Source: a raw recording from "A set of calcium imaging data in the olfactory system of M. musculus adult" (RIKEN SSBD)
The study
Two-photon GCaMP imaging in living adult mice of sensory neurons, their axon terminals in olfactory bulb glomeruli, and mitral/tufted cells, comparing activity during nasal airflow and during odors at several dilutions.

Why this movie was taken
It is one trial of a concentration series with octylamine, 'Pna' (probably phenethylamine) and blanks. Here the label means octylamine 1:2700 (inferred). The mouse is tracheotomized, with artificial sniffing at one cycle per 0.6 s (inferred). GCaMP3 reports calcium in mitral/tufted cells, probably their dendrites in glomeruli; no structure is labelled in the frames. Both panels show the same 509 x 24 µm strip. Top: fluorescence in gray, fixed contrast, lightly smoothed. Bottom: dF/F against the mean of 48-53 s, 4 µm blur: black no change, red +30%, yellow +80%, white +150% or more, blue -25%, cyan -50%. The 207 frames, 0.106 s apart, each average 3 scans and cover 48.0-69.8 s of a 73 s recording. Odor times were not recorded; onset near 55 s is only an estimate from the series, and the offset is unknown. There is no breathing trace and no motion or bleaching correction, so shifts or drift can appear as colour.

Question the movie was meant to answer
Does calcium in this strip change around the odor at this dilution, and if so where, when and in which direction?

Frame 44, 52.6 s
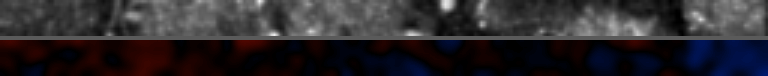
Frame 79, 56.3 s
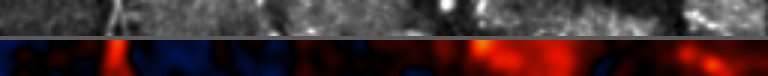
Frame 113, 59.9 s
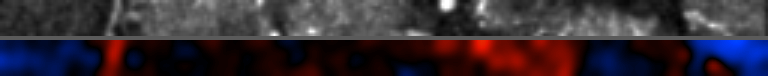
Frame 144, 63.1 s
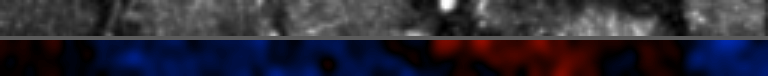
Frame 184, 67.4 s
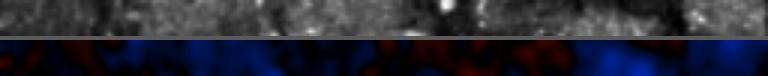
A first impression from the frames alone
A thin process stays excited inside a glomerulus-sized patch that is suppressed. Seen: from about 57.1 s the neuropil of the end patch sinks to 11-17% below baseline, while a thin process within it remains above baseline as a small island through about 61.7 s, pulsing with the sniff. Known: sister mitral/tufted cells share receptor input but can differ in lateral inhibition. Inference: this process may belong to a tufted or external tufted cell that escapes the inhibition, or to a cell of another glomerulus whose dendrite only passes through. Out-of-focus suppressed neuropil blurs into its signal, so its true gain is probably larger than measured.

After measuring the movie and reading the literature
A lit dendrite crosses a darkened bulb patch
In one mouse, a thin branch in a round patch of the olfactory bulb brightened in all four odor trials opened and not in the one odorless trial, while in the two octylamine trials the patch around it clearly dimmed.

Parentage first: whether this process belongs to the glomerulus it lies in was not tested, because that needs a z-stack or a single labelled cell. The only substitute, its resting response to airflow, gave no answer. Its excess resting light is small, and its sniff-locked fraction, 11%, is compatible with the neuropil's 14%. An earlier inference that it lacks airflow drive is withdrawn.

In the olfactory bulb, mitral and tufted cells gather receptor input in glomeruli. In this octylamine trial the bright end patch dims while a thin oblique process in it brightens, and this observation is confirmed. In the gray panel the process lies 71% above baseline, raised in 43 of 43 frames; neuropil away from it lies 30% below and the flanks about 9% below. Subtracting either of two flanks leaves a clear gain. The blurred panel shows only about +14% and -17%, so blur hid the contrast rather than made it. Averaging three scans cannot invert sign locally. One optical section can, however, overlay a process just above or below the patch.

The process rises at 55.1 s and stays up to 61.7 s; the patch sinks at about 57 s. Its sniff pulsing doubles while that of the neuropil nearly vanishes. It is excited in 4 of 4 odor trials and 0 of 1 blank. The patch is strongly suppressed in 2 of 4 odor trials, both octylamine, and only by 10% and 4% with 'Pna'. Excitation therefore does not depend on strong suppression, and the process is driven by odor rather than simply spared. All this is one mouse and one site.

Two origins remain close. A dendrite of another glomerulus crossing here (about 45%) would explain odor responses that the neuropil lacks, and agrees with imaging in which mitral/tufted suppression nearly always accompanies reduced glutamate input (PMC8059884). A sister cell with opposite sign (about 40%) would explain branch-like pieces that respond with it, and the early rise of the neuropil in 1 of 4 odor trials. Sniff-frequency correlations did not settle whether those pieces are one cell. Tufted identity and inhibition as mechanism are untested.

The nearest paper opened, PMC5890244, found excited and inhibited sister cells by electrophysiology; PMC6597857 found sister tufted cells with different timing. What is left as new is one imaged process against its surroundings. The record does not mention it, and the source paper could not be read. It is a real but modest finding, a new case of a known kind.

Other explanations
1. Sister mitral/tufted cell of the same glomerulus with opposite sign (about 40%). For: branch-like pieces in the patch; early neuropil rise in 1 of 4 odor trials; resting airflow fraction compatible with the neuropil's; known opposite-sign sisters (PMC5890244). Against: no neuropil rise with the other three odor trials; PMC8059884.
2. Other neurite: juxtaglomerular, external tufted of unknown parent, or lateral dendrite (about 12%). Label is inferred only.
3. Odor-locked axial motion (about 2%). Against: a thin region brightens while neighbours dim, 4 of 4 odor trials, 0 of 1 blank. Axial motion not measured.
4. Blur, averaging or display (about 1%). The 4 µm blur and colour scale reduce the contrast; the 3-scan average and light smoothing cannot invert sign locally. A single optical section can superimpose a process lying above or below the patch, which is rival to 'inside' and is not excluded.

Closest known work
Nearest: PMC5890244 (passages read): identified sister MT cells in awake mice; for all but the strongest ligand about one third first excited, one third inhibited, one third unresponsive. Same: opposite signs under shared input. Differs: spikes, identified glomerulus. Left as new: a single imaged process against its surrounding neuropil, at one site, parentage unknown.
PMC6597857 (passages read): artificial inhalation; sister tufted cells differ in timing; suppression rare. Differs: timing at somata.
PMC8059884 (passages read): glutamate and calcium of MT tufts in one glomerulus agree in polarity; one field shows excited and suppressed signals on different MT lateral dendrites. Differs: external plexiform layer, glutamate.
PMC6367436 (passages read): sniff-phase classes differ in lateral inhibition; no dendritic imaging.
PMC6175855 (passages read): fewer mitral cells respond to light than odor in one glomerulus; not opposite sign.
PMC11908152 (passages read): suppressed and non-monotonic whole MT glomeruli.

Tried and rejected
- Resting airflow drive as a parentage test: my first reading (process lacks it) failed. Excess sniff fraction is 11, 13, 44, 23 and 9% (Oca2700, Oca300, blank, Pna900, Pna8100) against neuropil 14, 15, 17, 13 and 8%; four of five amplitudes lie within about 1.4 standard errors of 'same fraction as neuropil', and the blank lies above it.
- Sniff phase as cell-type test: similar shifts in x115 and x480, fitted frequency differs between epochs.
- x115 or x480 as the same cell or parent: octylamine correlation 0.81 and 0.86 (Oca2700), but no matching Pna response.
- Branch identity by sniff-frequency correlation: side spot r 0.70 with process and 0.16 with neuropil in Oca2700, but 0.68 and 0.78 in Oca300 and 0.81 and 0.81 in Pna900, so not decisive. A spot farther right in the patch rises with the process in Pna8100 (+32%, r 0.81) but falls in both octylamine trials.
- Strong patch suppression as a general odor effect: 2 of 4 trials only.
- Bleaching or drift: cannot give opposite signs; blank negative.

